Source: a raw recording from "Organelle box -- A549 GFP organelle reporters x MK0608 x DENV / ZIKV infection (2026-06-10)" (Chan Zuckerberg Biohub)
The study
Live A549 human lung adenocarcinoma cells carrying one GFP organelle marker and one mCherry virus reporter are filmed with or without dengue or Zika virus, and with MK-0608, an inhibitor of viral genome replication, or DMSO vehicle.

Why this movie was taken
It is one of 9 fields from well 05, uninfected with 30 µM MK-0608, a control for the drug without virus; fields may overlap. Top left: GFP-SEC61B (endoplasmic reticulum), maximum projection that may not span the cells' depth. Top right: label-free phase, one plane. Bottom left: mCherry pAL17, a Zika translocation sensor; from general knowledge, such sensors are anchored in the endoplasmic reticulum and move to the nucleus when cut by viral protease. Bottom right: merge, GFP green, mCherry magenta. Spinning-disk confocal, 0.352 µm per pixel; four frames at 0, 6, 12 and 18 h after the first. Cells can move, divide or detach unseen between frames. Gamma 0.7, fixed contrast; the brightest parts can saturate. No bleaching, drift or focus correction.

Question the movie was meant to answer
Without virus but with MK-0608, how do the cells, their endoplasmic reticulum marker and the sensor's distribution look over 18 h, and does anything change?

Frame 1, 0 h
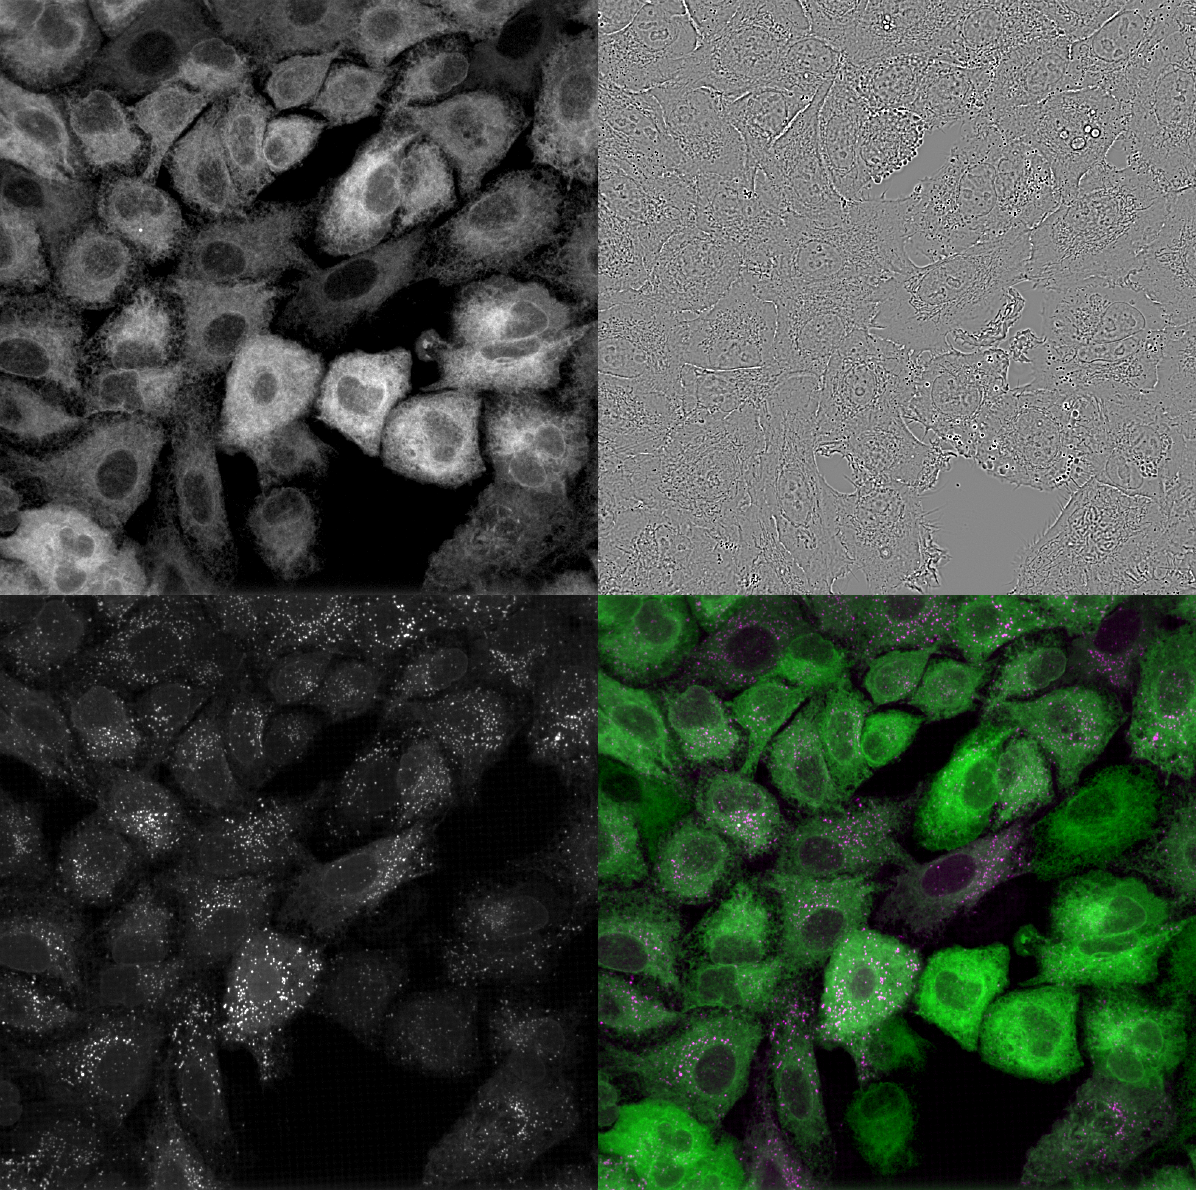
These A549 cells are lung epithelial cancer cells growing as a flat, nearly continuous sheet. Their endoplasmic reticulum, one membrane system running from the nuclear envelope to the cell edge, is marked by SEC61B, a subunit of the channel that feeds new proteins into it. Dengue and Zika replicate on this membrane, and the sensor should stay anchored there until viral protease frees its mCherry to enter the nucleus. MK-0608 is a nucleoside analogue aimed at the viral polymerase, so with no virus this well tests whether the drug alone disturbs the cells or triggers the sensor.

At the start most cells look healthy and spread, with intact nuclei and nucleoli, though some carry many vesicles or droplets, and debris lies in one of several gaps. Beside the largest gap one cell is entering mitosis: phase shows condensed chromosome threads, and its SEC61B has lost the smooth nuclear outline. Elsewhere SEC61B rims nuclei and thins to a lacy periphery. Its level varies widely, probably reflecting unequal expression; some areas dark for SEC61B are covered by cells in phase.

The sensor forms a weak cytoplasmic haze that also rims some nuclei, as expected of an ER-anchored protein, plus many puncta that do not match the ER pattern; they may be lysosomes holding acid-resistant mCherry, or aggregates. In most cells the nucleus is dimmer than the haze around it. In the single sensor-rich cell the two are about equal, perhaps from overlying cytoplasm, so there is no clear sign of cleavage.

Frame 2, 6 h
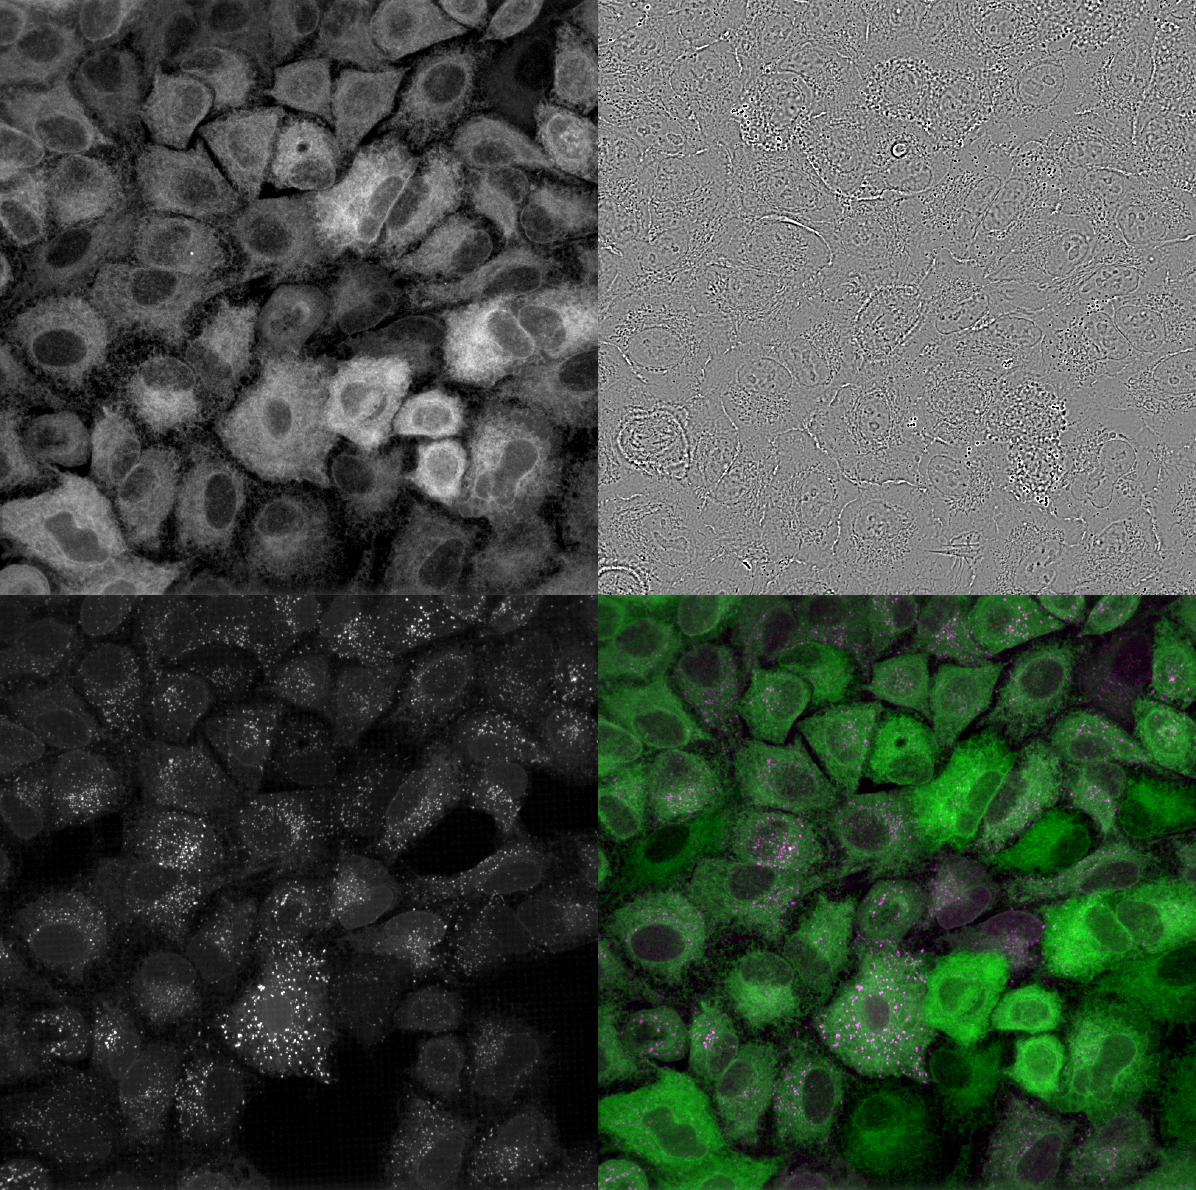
The sheet closes its gaps over these six hours. Several open spaces, the largest about 1,200 µm², are now essentially all covered, probably by cells migrating and flattening into the free area, so the drug is not visibly blocking motility or attachment. The sensor-rich cell beside the largest gap looks broader and its SEC61B signal is about a quarter weaker, yet its sensor haze is unchanged, so stretching of the ER alone may not explain the loss.

The cells are also dividing. Where the cell with condensed chromosomes lay there are now two cells with interphase nuclei, most likely its daughters. One strongly SEC61B-positive, droplet-rich cell has been replaced by two small cells with the same high SEC61B, weak sensor and droplets, and one SEC61B-poor, sensor-expressing cell by two smaller ones of the same kind. Three cells, one cut by the field's edge, are compact and ringed in phase. In the two seen whole, ER and sensor puncta surround an irregular dark core without a nuclear envelope, so they are probably in mitosis. Another cell has a round vacuole that excludes the ER.

The other cells keep their nuclear envelopes and lacy ER. The sensor remains punctate and cytoplasmic; haze covers the nucleus of the sensor-rich cell as before, and those of the two SEC61B-poor cells about as strongly as parts of their cytoplasm. No nucleus stands out far above its cytoplasm, so there is still no convincing sign of cleavage.

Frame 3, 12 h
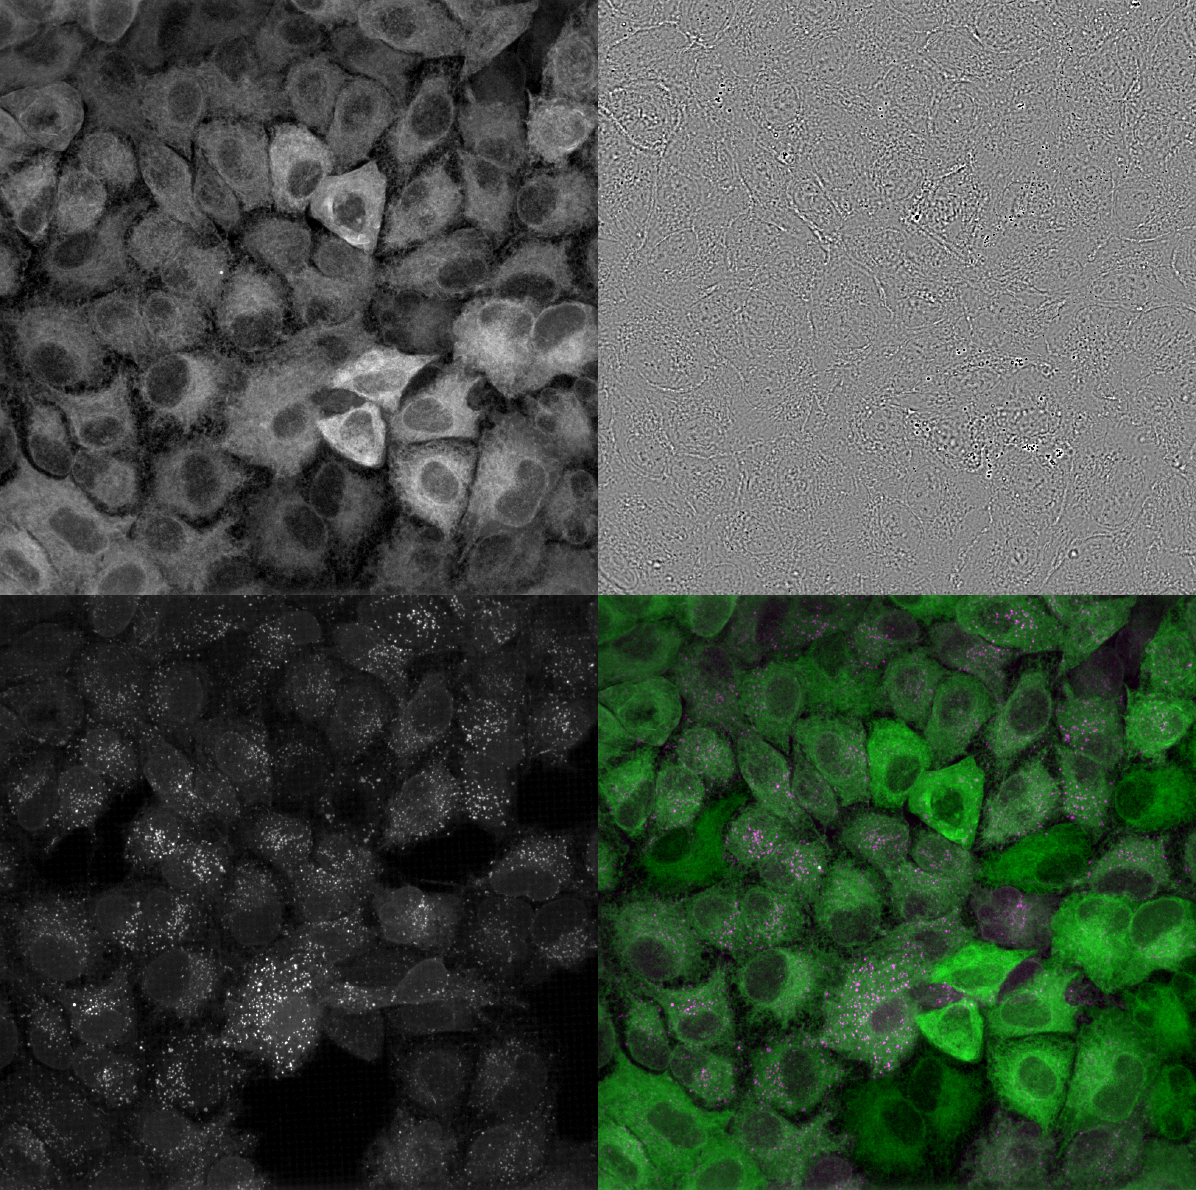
The sheet keeps proliferating and repacking under MK-0608. None of the ringed cells seen at 6 h is still ringed where it lay, so they probably finished mitosis and respread. The small paired SEC61B-rich cells from 6 h have spread into larger cells with oval nuclei and SEC61B weaker by about 30%, as expected of daughters flattening after division. Beside them, the SEC61B-rich cell with a folded nucleus has been replaced by two equally SEC61B-rich, angular cells, probably another division missed between frames. A new compact, ringed cell lies near the field's edge; its ER surrounds an irregular dark core, so it is probably in mitosis. Farther up, a second angular SEC61B-rich cell also has an irregular core ringed by bright ER and may be entering mitosis or stressed. The earlier vacuole is no longer recognisable, so it probably emptied or collapsed.

A cell with little SEC61B but some sensor now stretches past the lower angular pair, showing as dark wedges between its neighbours in the ER signal. The sensor-free patches still contain SEC61B-positive cells, so they reflect unequal sensor expression.

Nuclear envelopes and lacy ER persist in the interphase cells. The sensor stays punctate; the sensor-rich cell's nuclear-region haze is unchanged, and the SEC61B-poor cells again show haze over their nuclei about level with their cytoplasm, perhaps partly from overlying cytoplasm. None is clearly filled.

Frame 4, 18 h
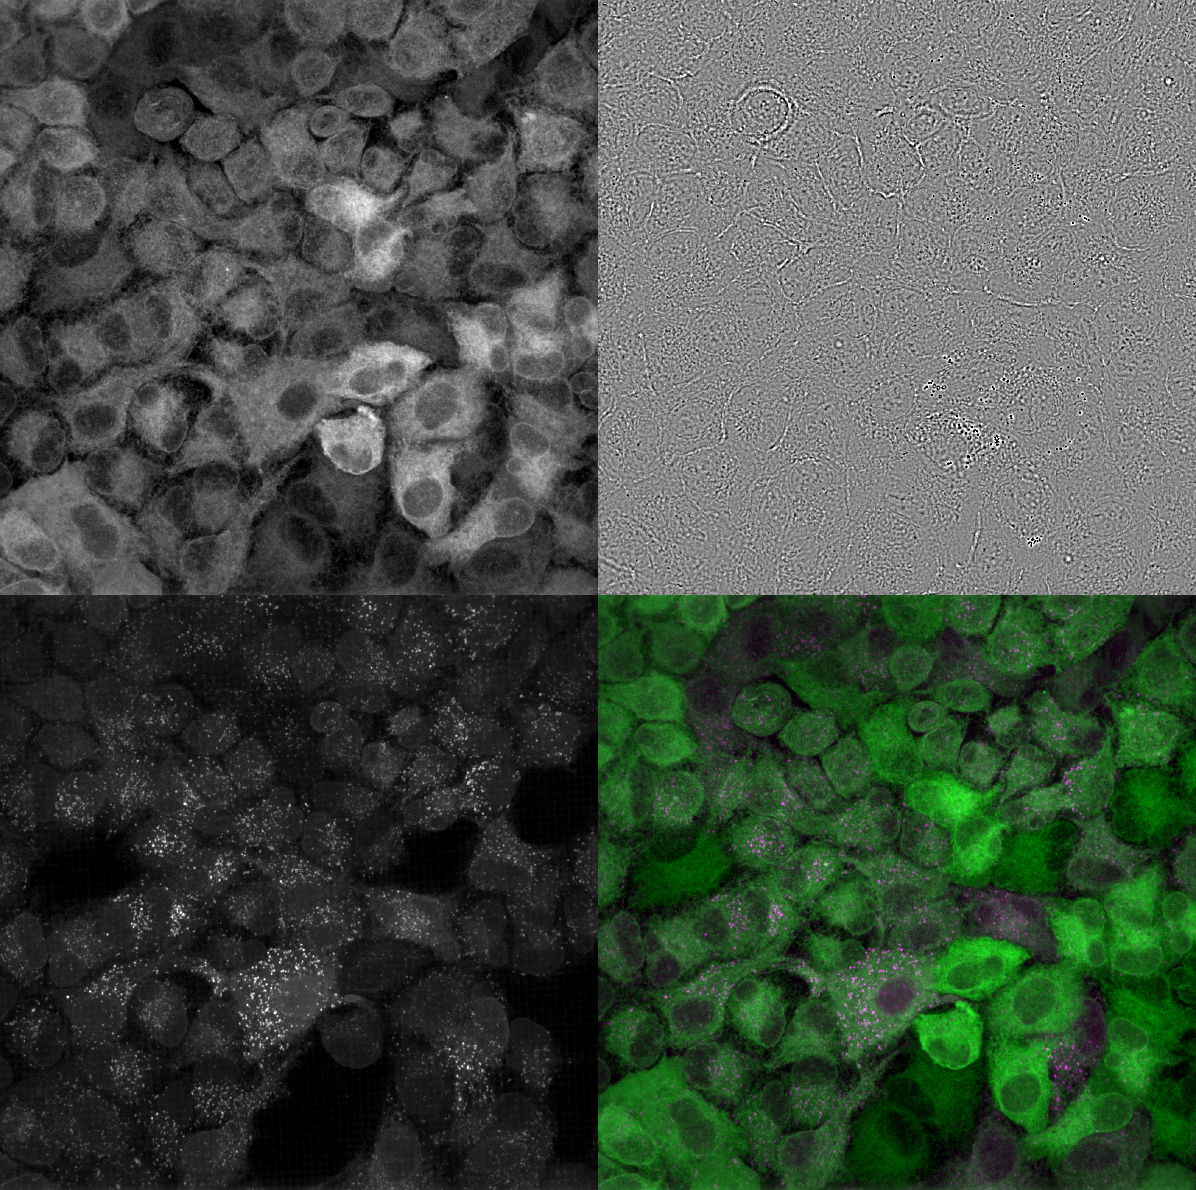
The sheet is now crowded: cells near the field's upper edge are smaller and more compact, many nuclei sit off-centre, and neighbours seem to overlap. By hand count the nuclei in view have risen from about 50 at 0 h to at least 85, so continued division in limited space, with some cells moving in, probably explains this. Where the ringed cell lay at 12 h there are now two adjacent spread cells with the same even sensor haze and few puncta, most likely its daughters. Another round, ringed cell nearby has swirled ER and no clear nuclear envelope, so it may be in mitosis.

One cell of the lower angular SEC61B-rich pair has contracted into a rounder shape with a bright ER rim and dense droplets, while its sister stays spread. It may be rounding, stressed or squeezed. Farther up, the angular SEC61B-rich cell with the irregular core is gone, and two strongly SEC61B-positive cells lie close together nearby. They may be its daughters, but their sensor haze is stronger, so the link is uncertain. Several nuclei look lobed or have small round bodies beside them, which could be micronuclei or overlap.

ER continuity and nuclear envelopes persist in the interphase cells. The sensor remains punctate; the sensor-rich cell keeps the same nuclear-region haze, with no new filling. Over 18 h there is no convincing cleavage or widespread ER collapse.

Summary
A549 cells form an epithelial sheet that fills space by spreading, migrating and dividing. Their endoplasmic reticulum (ER), marked by SEC61B, is continuous with the nuclear envelope and reshapes as the cells change shape or divide. Without viral protease, the sensor should remain uncut and out of the nucleus.

At 0 h the sheet had several open gaps, SEC61B and sensor levels varied widely, and one cell was entering mitosis. By 6 h the gaps were covered, that cell and at least two others had been replaced by likely daughter pairs, and three cells were ringed and probably mitotic. The sensor-rich cell's SEC61B had weakened by about a quarter without loss of its sensor haze. By 12 h the small SEC61B-rich pair had flattened, another likely pair had appeared, and a new ringed cell was probably in mitosis. By 18 h that cell had been replaced by two, nuclei in view had risen from about 50 to at least 85, and one SEC61B-rich cell had contracted. Interphase cells kept nuclear envelopes and perinuclear ER throughout, and the sensor stayed mainly as cytoplasmic puncta over a weak haze.

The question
Largely answered for gross effects. Without virus but with MK-0608, the cells stay attached, close their gaps (0 to 6 h), divide (mitosis at 0 h, probable mitoses at 6 and 12 h, likely daughters at 6, 12 and 18 h) and become crowded (18 h). The ER keeps its reticular pattern in all four frames, changing mainly with cell shape, mitosis and packing. The sensor stays punctate and no nucleus switches to clearly filled: nuclear haze is typically about 0.7 of the surrounding signal at every time. Two vehicle-treated uninfected fields give the same ratio, with similar puncta; one also began with gaps and closed nearly all of them by 12 h. In an infected vehicle field the brightest nuclei reach four to seven times their surroundings by 12 to 18 h, so such activation would have been seen. The drug therefore causes no obvious collapse or sensor activation here. A slower cycle, mild ER stress or modest death would need more fields and shorter intervals.

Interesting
1. The sensor forms puncta in most expressing cells, unlike the reticular SEC61B pattern. They may be lysosomes retaining mCherry, which can be released from fusion proteins there (PMC3931630), or aggregates. The brightest puncta dim by about a third over 18 h while their number does not fall; vehicle fields dim by about a fifth, and focus or bleaching could contribute. I am confident of the mismatch but not of their identity. LAMP1 or LysoTracker co-labelling, bafilomycin and an mCherry immunoblot would test this.

2. The sensor-rich cell shows haze over its nucleus about equal to its cytoplasm, unchanged at all four times, and a few SEC61B-poor cells show a fainter version. This could be overlying cytoplasm in the projection, basal cleavage or leakage, and would lower the assay's contrast. The haze is clear, its cause uncertain. Single optical sections, a cleavage-dead sensor and an immunoblot for cut product would separate these.

3. Several SEC61B-rich cells in the lower group carry dense droplets, as do their likely daughters. High SEC61B is not required: at 6 h other droplet-rich cells had less than half as much, and a vehicle field has droplet-rich cells too, so the droplets need not reflect the marker or the drug. They may mark a clone or a metabolic state. Confidence is low, as focus alters phase contrast, most obviously at 12 h. BODIPY staining across SEC61B levels, with and without drug, would test it.

